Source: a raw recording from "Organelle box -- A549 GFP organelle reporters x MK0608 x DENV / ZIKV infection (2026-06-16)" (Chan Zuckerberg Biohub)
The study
Live human A549 lung adenocarcinoma cells carrying a GFP organelle marker and an mCherry virus reporter are imaged with or without infection, and with MK-0608 (an inhibitor of viral genome replication) or DMSO, its solvent. With this marker, the arms are uninfected or dengue-infected, each with DMSO or 30 µM MK-0608.

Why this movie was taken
It is one field of the dengue plus DMSO arm, from a collection not selected for what it shows. Top left: GFP-G3BP1, a stress granule marker. Top right: label-free phase, one plane. Bottom left: mCherry pAL40, a dengue infection sensor; from general knowledge, such sensors are anchored in the endoplasmic reticulum and move into the nucleus once the viral protease cuts them. Bottom right: merge, GFP green, mCherry magenta. Four frames, at 0, 6, 12 and 18 h after the first; filming began a few hours after virus was added, dose not given. 0.353 µm per pixel; spinning-disk confocal. GFP is a maximum projection that may not span the whole cell depth. Gamma is 0.7, bright parts can saturate, and bleaching, drift and focus are uncorrected. Cells can move, divide or detach unseen between frames.

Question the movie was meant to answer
How, if at all, do the distributions of G3BP1 and the dengue sensor change over 18 h in infected cells without the antiviral?

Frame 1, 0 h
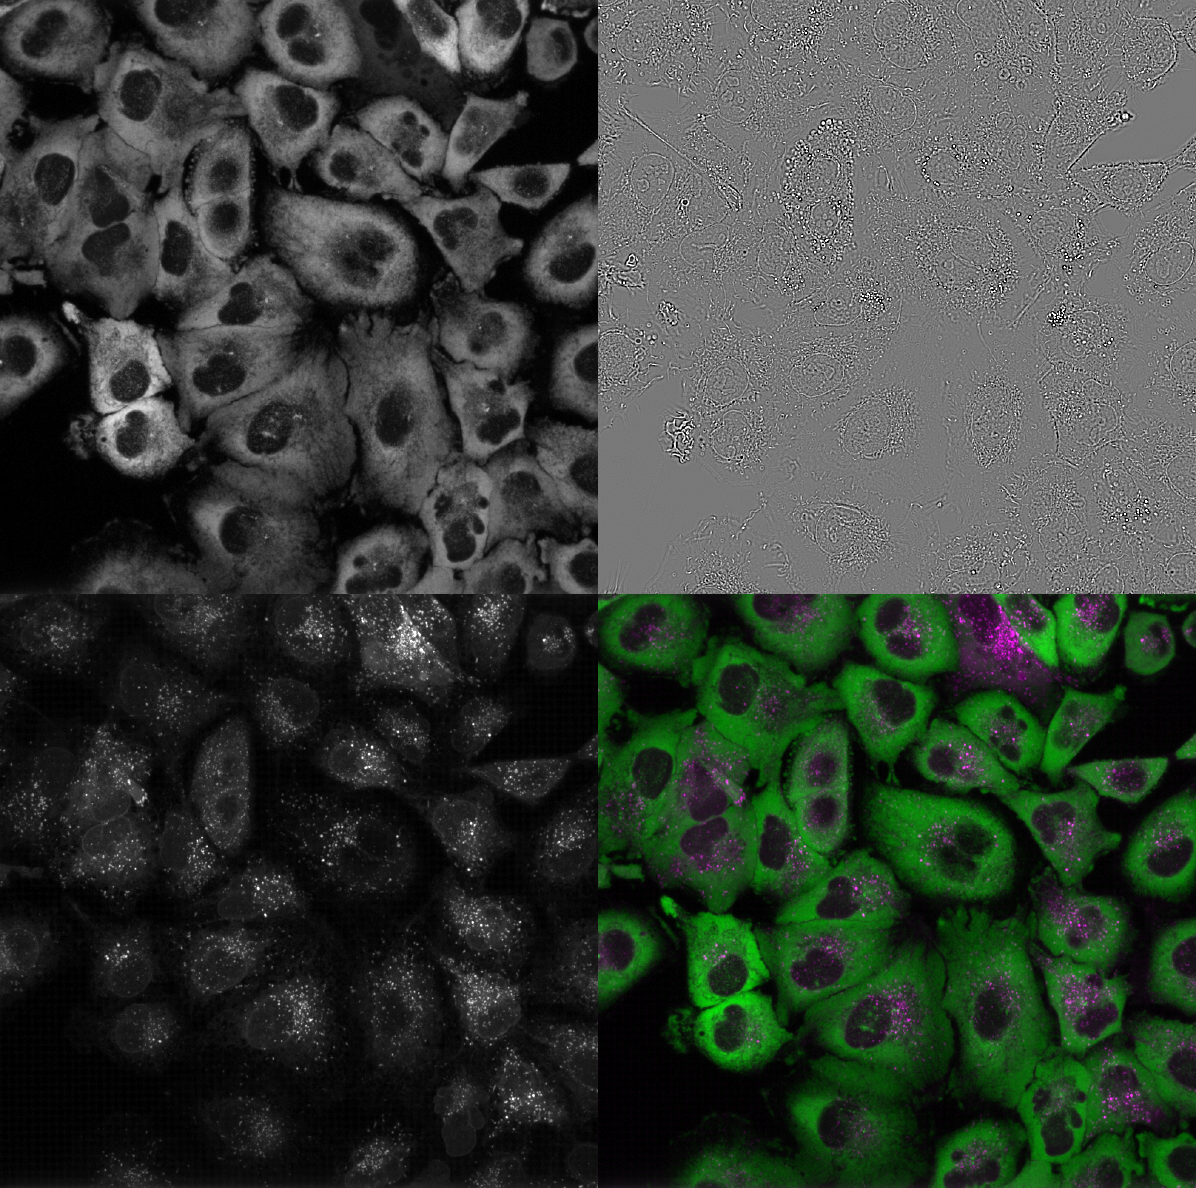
These A549 cells carry two reporters that read different sides of an infection. G3BP1 is an RNA-binding protein that is normally dispersed in the cytoplasm. When stress stalls translation, it condenses with untranslated mRNA into stress granules. Dengue translates its polyprotein and replicates on ER membranes, and in other work it often suppresses granule assembly, so granules need not accompany infection. The sensor should sit on the ER until the viral protease NS2B3 cuts it, freeing mCherry to enter the nucleus. With only DMSO present, replication is unrestrained, and the movie asks whether either protein relocates.

At this point the cells look mostly unstressed and show no clear sensor activation. G3BP1 fills the cytoplasm smoothly and is largely excluded from the nuclei, many of them lobed or fragmented. The few tiny specks beside nuclei are too sparse to call a stress granule response. The sensor shows a faint cytoplasmic haze with some nuclear rims, as expected for ER, plus many perinuclear puncta, probably mCherry accumulating in lysosomes. A few nuclei carry weak signal, which could be early cleavage or ER lying above and below them. One sensor-rich cell has little G3BP1, so expression varies between cells, and brightness alone cannot identify infection.

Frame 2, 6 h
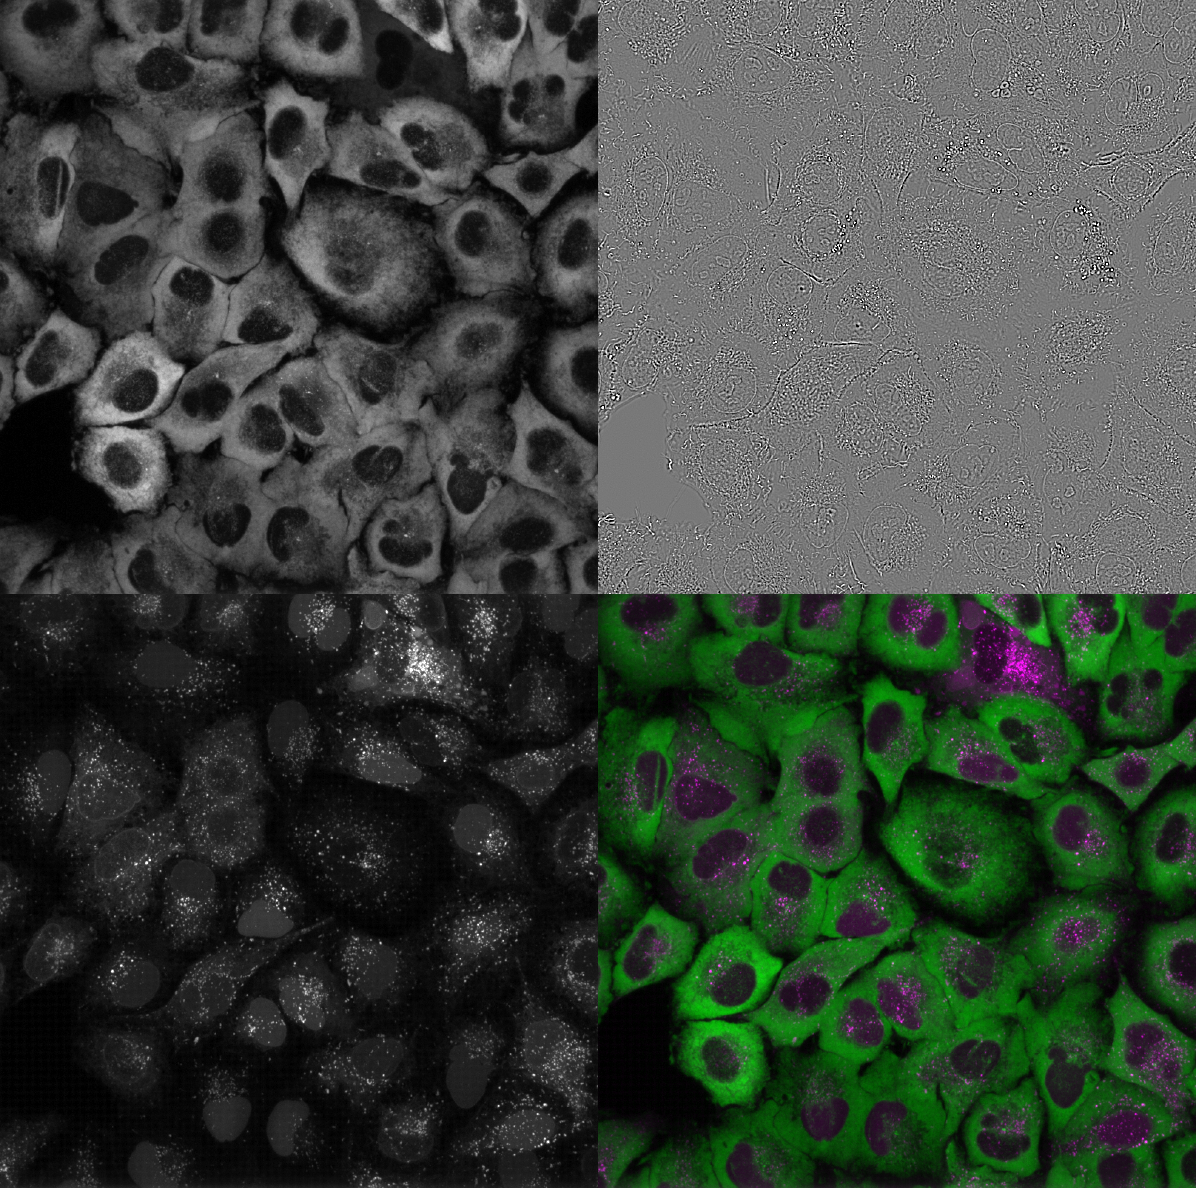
Dengue protease has probably become active in many of these cells. Sensor mCherry now fills about half of the nuclei as smooth, sharply bounded ovals, often two or more times brighter than the surrounding cytoplasm, which ER lying above and below a nucleus would not readily produce. This fits translation of incoming and newly made viral RNA yielding enough NS2B3 to cut the sensor loose from the ER. An uninfected field filmed in parallel shows no such shift at this time, so the change goes with infection, although cleavage itself is still inferred. The response is uneven: a pair of adjoining cells and the very large cell beside them still have nuclei no brighter than their cytoplasm, probably because they are uninfected or at an earlier stage. The perinuclear puncta persist in both groups, and in uninfected cells, so they do not report cleavage.

G3BP1 stays dispersed and cytoplasmic, with only sparse specks, even in cells with sensor-filled nuclei. Protease activity is thus not accompanied by visible stress granules at this sampling, whether because dengue blocks assembly or because translation has not stalled. The cells have also closed most gaps between them, so infection has not stopped them spreading or moving.

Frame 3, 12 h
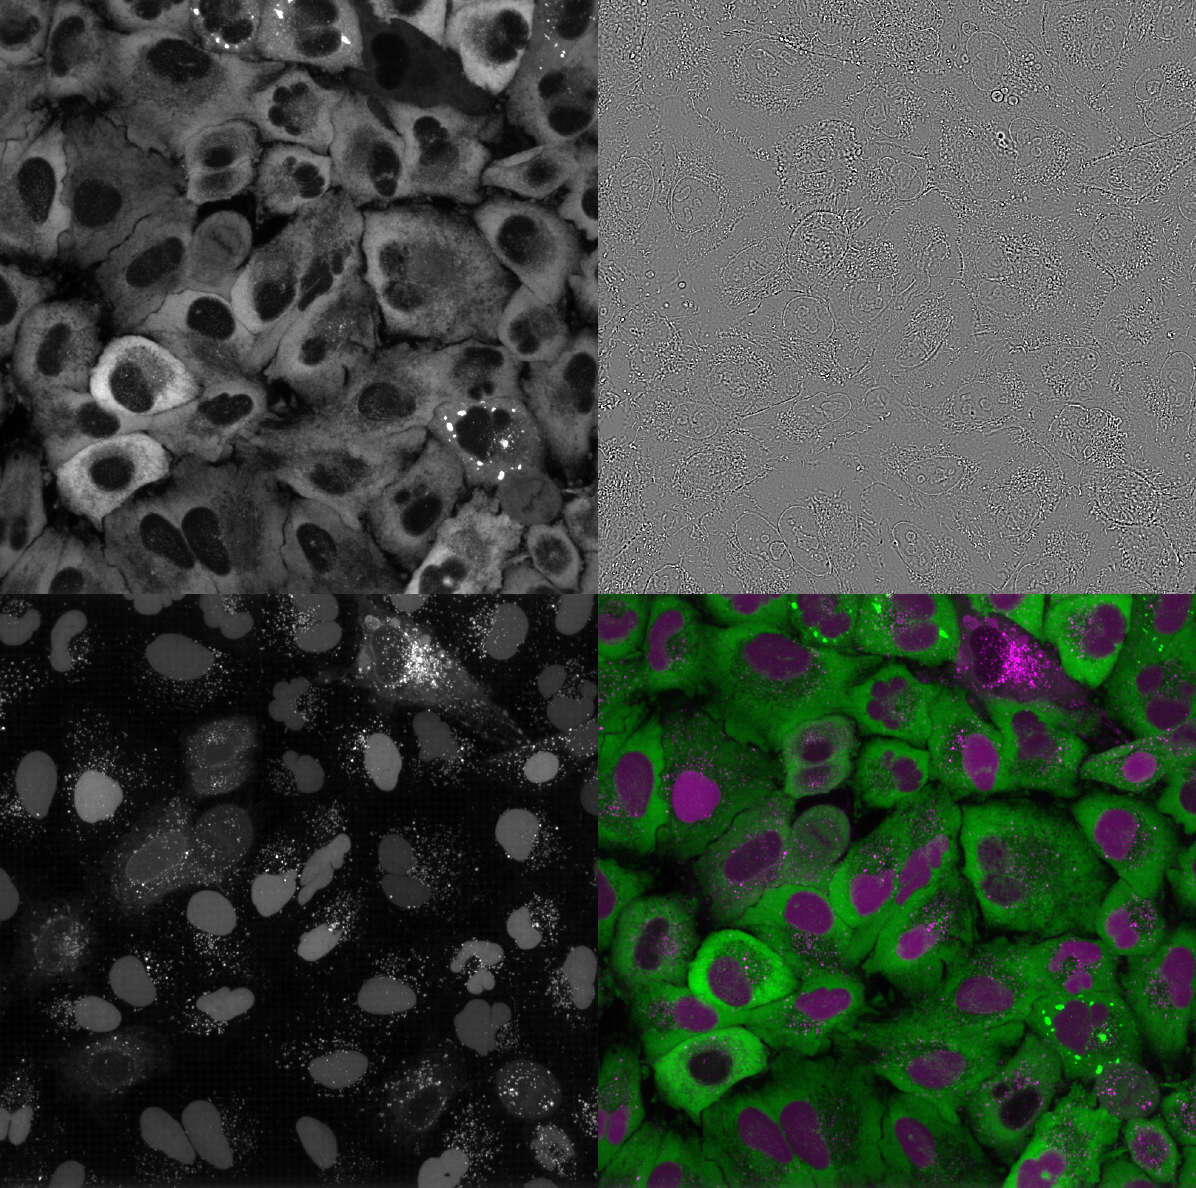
Dengue protease activity has probably spread through most of this field: sensor mCherry now fills most nuclei, roughly twice as bright as at 6 h, while their cytoplasmic haze has faded to well under half. Uninfected cells filmed in parallel keep their haze, so this fits cleavage draining the ER pool better than bleaching. The very large cell, if it is the same one, has now converted, though its nuclei are still weak, so at 6 h it was probably at an earlier stage. A minority, including the adjoining pair and the sensor-rich, G3BP1-poor cell, keep a cytoplasmic sensor and a darker nucleus. Two cells have rounded up with metaphase-like plates, one against an unconverted cell and one against the most clumped cell, so cells still enter mitosis; without a nuclear envelope, their sensor cannot be read.

G3BP1 has now condensed in a few cells. One cell carries irregular clumps up to about 3 µm across around a lobed nucleus, with others clustered in the nuclear notch; a binucleate cell that was smooth at 0 and 6 h has similar clumps, and another cell has smaller round foci. These are consistent with stress granules. Diffuse G3BP1 in the most clumped cell still lies within the range of its smooth neighbours, so much of the protein stays uncondensed. The clearest examples have sensor-positive nuclei, yet most sensor-positive cells stay smooth. Perhaps viral double-stranded RNA occasionally activates PKR, halting translation, while dengue usually prevents this; granules could also come and go unseen between frames.

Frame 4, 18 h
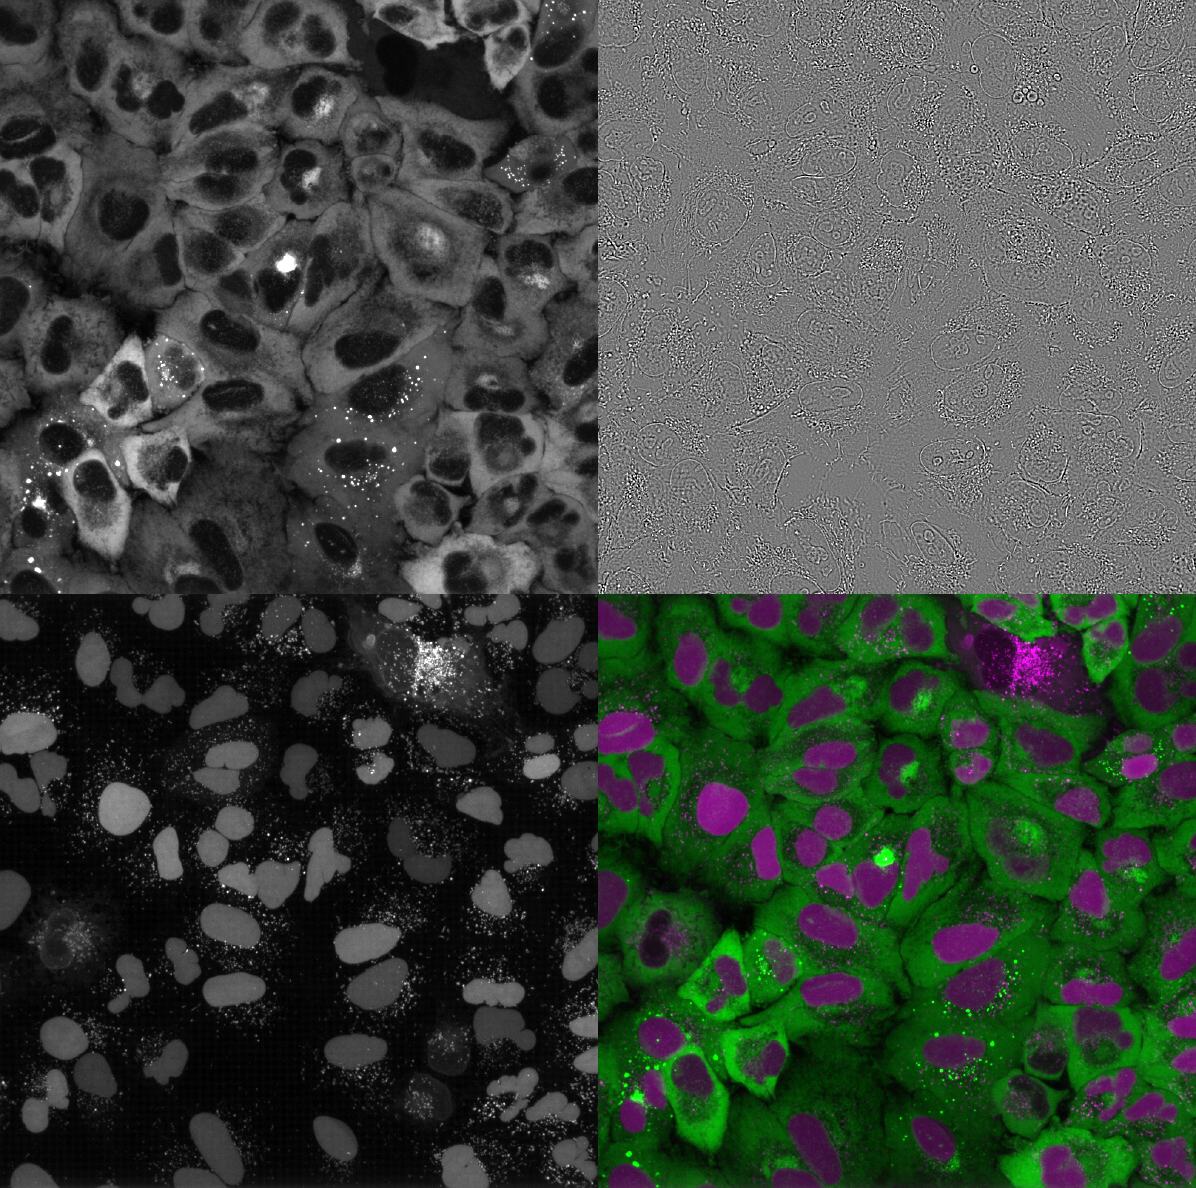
Dengue protease activity has probably reached nearly the whole field: sensor mCherry fills almost every nucleus. The adjoining pair that sat in hazy, uncleaved cytoplasm at 12 h appear to have filled nuclei, but some haze still surrounds them, as if their ER pool is only now draining. The metaphase cell beside an unconverted neighbour has been replaced by two adjoining cells with filled nuclei, probably its daughters. Only a few holdouts remain, including the sensor-rich, G3BP1-poor cell, whose ER pool may be too large to drain or which may be uninfected.

G3BP1 condensation has changed cells as well as spread. The binucleate cell that held clumps at 12 h is smooth again, with its sensor still nuclear, so its granules probably dissolved within 6 h; the most clumped cell has no obvious counterpart. Other sensor-positive cells now carry scattered round foci, mostly near 1 µm, consistent with stress granules or RNase L-dependent bodies, alongside some larger clumps. New cloudy patches lie against nuclei, often in their notches, and one cell has a very bright compact mass. Similar patches appear in another infected field but not in the uninfected ones examined, so thicker cytoplasm alone is a poor explanation. In other work dengue RNA binds and colocalizes with G3BP1 [PMC4081823], so G3BP1 may be gathering near replication sites, though nothing here marks viral RNA. Sensor relocation is thus widespread and comes first across the field; G3BP1 changes are later and confined to a minority.

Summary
Dengue translates and replicates its RNA on ER membranes. Its NS2B3 protease should cut the ER-anchored sensor, sending mCherry into the nucleus. G3BP1 shows whether untranslated mRNA is gathering into granules. At 0 h the sensor showed cytoplasmic haze and perinuclear puncta, with little clear nuclear signal, and G3BP1 was smoothly cytoplasmic. By 6 h sensor filled about half of the nuclei while G3BP1 remained dispersed. By 12 h most nuclei were brighter and the haze had faded, as if cleavage were draining the ER pool; a few cells now held bright G3BP1 clumps. By 18 h almost every nucleus was sensor-positive, and a minority of cells carried round G3BP1 foci, perinuclear patches or, in one cell, a compact mass, while a binucleate cell had lost its 12 h clumps. The staggered conversion suggests that cells were infected at different times, or that protease accumulated at different rates. The monolayer also became more crowded; two metaphase cells at 12 h show that division continued, and migration may have added cells.

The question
The movie answers this largely for the sensor and partly for G3BP1. The sensor moves from the cytoplasm into about half of the nuclei by 6 h, most by 12 h and nearly all by 18 h, with a few holdouts. G3BP1 stays diffuse in most cells; bright clumps appear at 12 h, and foci and perinuclear patches at 18 h, only in a minority. Sensor relocation therefore comes first across the field and does not require visible granules. Clumps can be transient: in the one traceable binucleate cell they are present only at 12 h. Six-hour gaps still prevent following most cells or excluding brief granules. In uninfected fields filmed in parallel the sensor stays cytoplasmic through 18 h, which ties its relocation to dengue. In one infected field with MK-0608, relocation is absent at 6 h and reaches about half of nuclei by 18 h, so limiting genome replication appears to delay it without abolishing it. The G3BP1 link is weaker: perinuclear patches recur in another infected field and not in the uninfected fields examined, but one uninfected cell also held a few granules.

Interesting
1. The G3BP1 foci may be of more than one kind. The largest 12 h clumps are irregular and up to about 3 µm; many 18 h foci are round and near 1 µm, though the two sizes overlap. In other work, wild-type A549 cells given synthetic double-stranded RNA formed small RNase L-dependent bodies, and PKR-dependent stress granules appeared when RNase L was removed [PMC7008361]. Dengue-infected Huh7 cells suppress stress granules even with PKR phosphorylated [PMC5225315]. Both kinds may occur here (low confidence). TIA1, PABP and phospho-eIF2α staining, with PKR or RNase L knockouts, would test this.

2. The cloudy perinuclear G3BP1 at 18 h, seen in several cells with relatively dim sensor-positive nuclei, could mark replication sites or another RNA-rich condensate. I am confident of the patches, but not of their identity or the link to dim nuclei, since one has a brighter nucleus. Double-stranded RNA and NS3 staining, with a free-GFP control for cytoplasmic thickness, would help.

3. The sensor-rich, G3BP1-poor cell keeps its cytoplasmic sensor through 18 h. It may be uninfected, resistant, or have excess sensor (unsure). Staining for viral RNA and NS3, and comparing cells sorted by sensor level, would separate these.

